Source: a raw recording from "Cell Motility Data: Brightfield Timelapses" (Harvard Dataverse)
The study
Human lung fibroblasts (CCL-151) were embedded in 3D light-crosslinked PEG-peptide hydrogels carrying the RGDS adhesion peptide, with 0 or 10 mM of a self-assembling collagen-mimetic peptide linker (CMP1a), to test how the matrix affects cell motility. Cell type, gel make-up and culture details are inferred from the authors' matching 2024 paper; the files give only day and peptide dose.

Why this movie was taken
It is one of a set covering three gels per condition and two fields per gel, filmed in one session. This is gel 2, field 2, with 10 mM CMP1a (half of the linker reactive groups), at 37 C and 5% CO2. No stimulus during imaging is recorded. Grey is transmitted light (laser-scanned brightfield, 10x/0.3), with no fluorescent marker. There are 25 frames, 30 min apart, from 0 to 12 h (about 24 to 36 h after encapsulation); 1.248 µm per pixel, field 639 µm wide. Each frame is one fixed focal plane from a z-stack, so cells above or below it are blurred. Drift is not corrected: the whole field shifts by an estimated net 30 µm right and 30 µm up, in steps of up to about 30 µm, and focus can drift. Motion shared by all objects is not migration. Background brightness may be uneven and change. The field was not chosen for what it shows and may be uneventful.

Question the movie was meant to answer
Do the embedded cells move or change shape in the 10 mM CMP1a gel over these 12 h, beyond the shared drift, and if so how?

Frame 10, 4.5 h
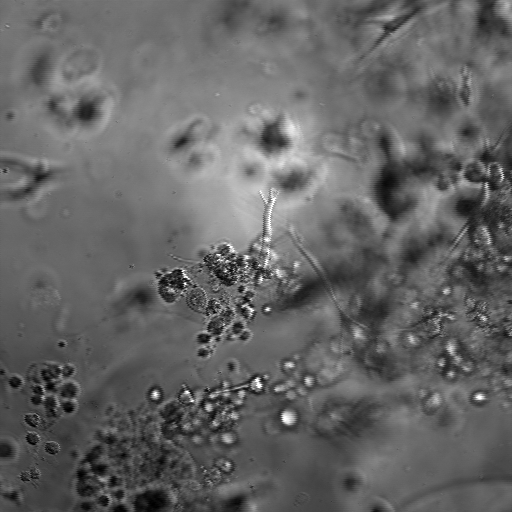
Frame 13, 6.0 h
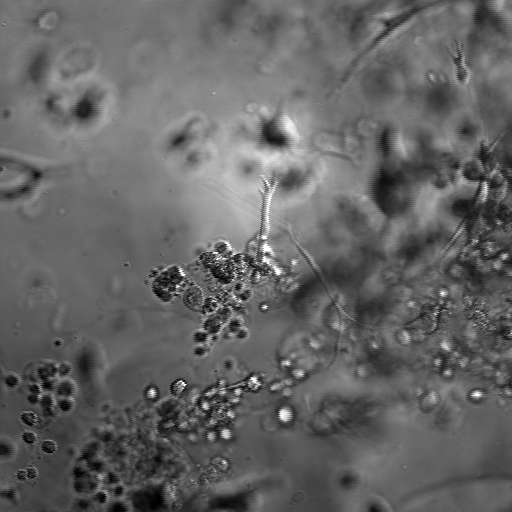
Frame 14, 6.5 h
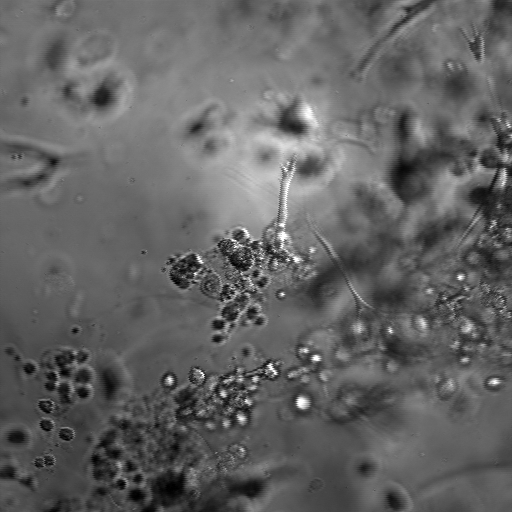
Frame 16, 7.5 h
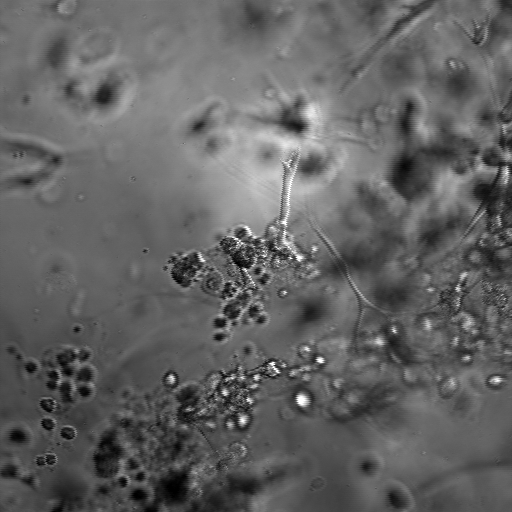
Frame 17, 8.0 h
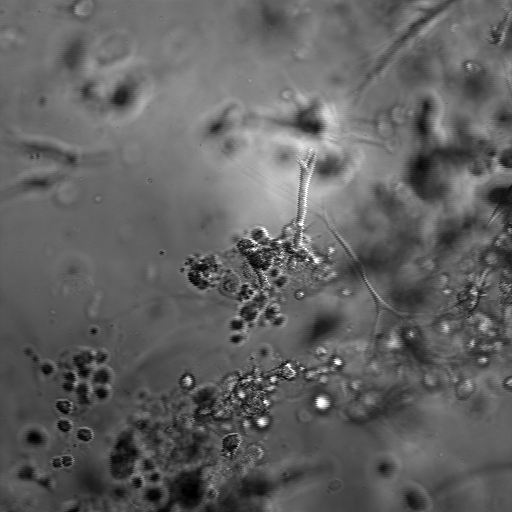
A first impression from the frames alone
An out-of-focus cell spreads into a long multipolar star, then compacts about when a neighbour's process arrives. Seen: this body is compact and slightly spiky at 4.0 h. By 7.5-9.0 h it has a dark arm on one side and fine straight processes fanning out on the other. By about 10.0-10.5 h the dark arm has thinned and the body is small and compact, as the upper-right spindle's tip reaches its edge in projection. The notes mention it only as a dark cell that the spindle reached. Established: fibroblasts often retract protrusions after contact (contact inhibition of locomotion), mostly shown on flat substrates. Inference: a contact or matrix-tension response in 3D is possible. Focus change could mimic compaction, and overlap in one plane is not proof of contact.

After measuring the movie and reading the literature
Embedded fibroblast retracts arms as neighbour's process approaches
One blurred fibroblast in a synthetic gel grew two thin arms over a few hours and lost both from view within about an hour and a half as a neighbour's forked process closed in, but other arms vanish with no neighbour near, so a response to the neighbour is not shown.

Does a fibroblast that lies out of focus in this gel pull in its arms because a neighbour reached it? That needs two tests that could not be run: the z-stack, to show shared depth and true contact, and a count of how often arms vanish by chance. What follows is one cell and one approach.

The loss of arms is seen. With drift removed, a dark arm grows leftward and is strongest at 8.5 h, reaching about 45-55 um from the body's centre. It weakens at 9.0 h and its distal part is gone by 10.0 h, though a stub stays. A fine upper-left process appears at 6.0-6.5 h, is longest at 9.0 h and is gone by 10.5 h. Five neighbouring objects look the same from 9.0 h onward (correlation 0.94-1.00), which makes a general change of focus unlikely. Earlier the controls are weaker: one bead changes between 8.0 and 8.5 h. A particle beside the upper-left process also changes appearance at 10.0-10.5 h, so a local tilt or depth change remains possible.

The first description needs correction. The dark body does not shrink as the arms go; its area is greatest at 10.0 h. Fine processes on its right persist to the end.

The timing is suggestive. The neighbour's tip is 36 um from the dark body at 8.5 h, 24 um at 9.0 h, 15 um at 10.0 h and 9 um at 10.5 h. The left arm starts to weaken before the gap closes, although thin processes hidden in the halo could have met sooner. The same cell lost a separate upper spike by 8.0-8.5 h with the tip still 45-36 um away. The body shifted about 8 um away from the neighbour and then came back.

Other cells give examples, not a rate. In a sister gel a much longer process withdrew with no process approaching in the plane, and in a gel without the peptide one branch of a fork was lost. A star-shaped cell reached a cluster while another of its arms lengthened.

Ordinary protrusion turnover explains this best, at about 60%; contact or near-contact response about 20%, tilt out of the plane about 13%, and matrix pull about 7%. Continuous extension and retraction by fibroblasts in 3D collagen is in print (PMC2764386); only the coincidence with an approach is left, in one cell. The record does not mention it, and the authors' paper could not be opened.

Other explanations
1. Contact or near-contact retraction (contact inhibition of locomotion), about 20%. For: near-synchronous loss of two arms as the tip closes in; the body shifts about 8 um away from the tip at 9.5-10.0 h. Against: 1 event; the left arm weakens before the gap closes; arms lost point away from the newcomer; right-side processes persist; the body returns by 11.0 h. One counter-example: a star cell reaches a cluster (frames 11-13, 10 mM gel 1 field 1) while its lower arm lengthens, also only in projection.
2. Arms tilt or move out of the single plane, or local focus change, about 13%. For: the body is always out of focus; a particle beside the upper-left process changes appearance at 10.0-10.5 h. Against: five neighbour patches are stable from 9.0 h, which makes a global focus change unlikely but says nothing about local tilt.
3. Pull or strain through the matrix, about 7%. For: loss begins at a distance, and that particle's change could be local gel movement. Against: the body first moves away from the neighbour. Not properly tested: neighbour patches were matched with a +/-3 px (3.7 um) search and one was itself used for registration, so small displacements would be missed.
4. Rounding for division or death: no daughters or fragments seen by 12 h.

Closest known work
PMC2764386 (opened, passages), the nearest: ocular fibroblasts within 3D collagen continuously retract existing protrusions while new ones form, and this persists after spreading. Same: multipolar 3D fibroblast, extension and retraction over hours. Differs: collagen, ocular cells, z-stacks, no link to a neighbour in the passages read. Left as new: only the coincidence with an approach, in 1 cell.
PMC3857815 (opened, passages): dermal fibroblasts in MMP-degradable PEG gels are multipolar and move by elongation, attachment, body translocation and rear release. Differs: no contact-timed retraction in the passages read.
PMC5988567, PMC4552721, PMC3877381 (not opened, abstracts): contact inhibition of locomotion in neural crest, with protrusion collapse on contact (PMC3877381).
PMC4509518 (not opened): review recalling Abercrombie's chick heart fibroblasts slowed by contact.
PMC13306593 (opened, passages): same laboratory's later gels; not about contact.

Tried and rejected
Global focus change as the cause of the loss after 9.0 h: judged unlikely from five neighbour patches; local tilt not tested, and controls before 8.5 h are weaker. Drift: registration windows agree within a few px except the one with the moving cell, with a local correction added. Body compaction by area: rejected. Duplicate frames: none. Spindle kymograph along a straight line: unreliable because the body's halo and the slender stub cross it, so tips were marked by eye. Projection: one fixed plane could produce apparent contact and apparent shortening. Not done: z-stack test, blind tip marking, statistical test of coincidence, systematic count in other movies.

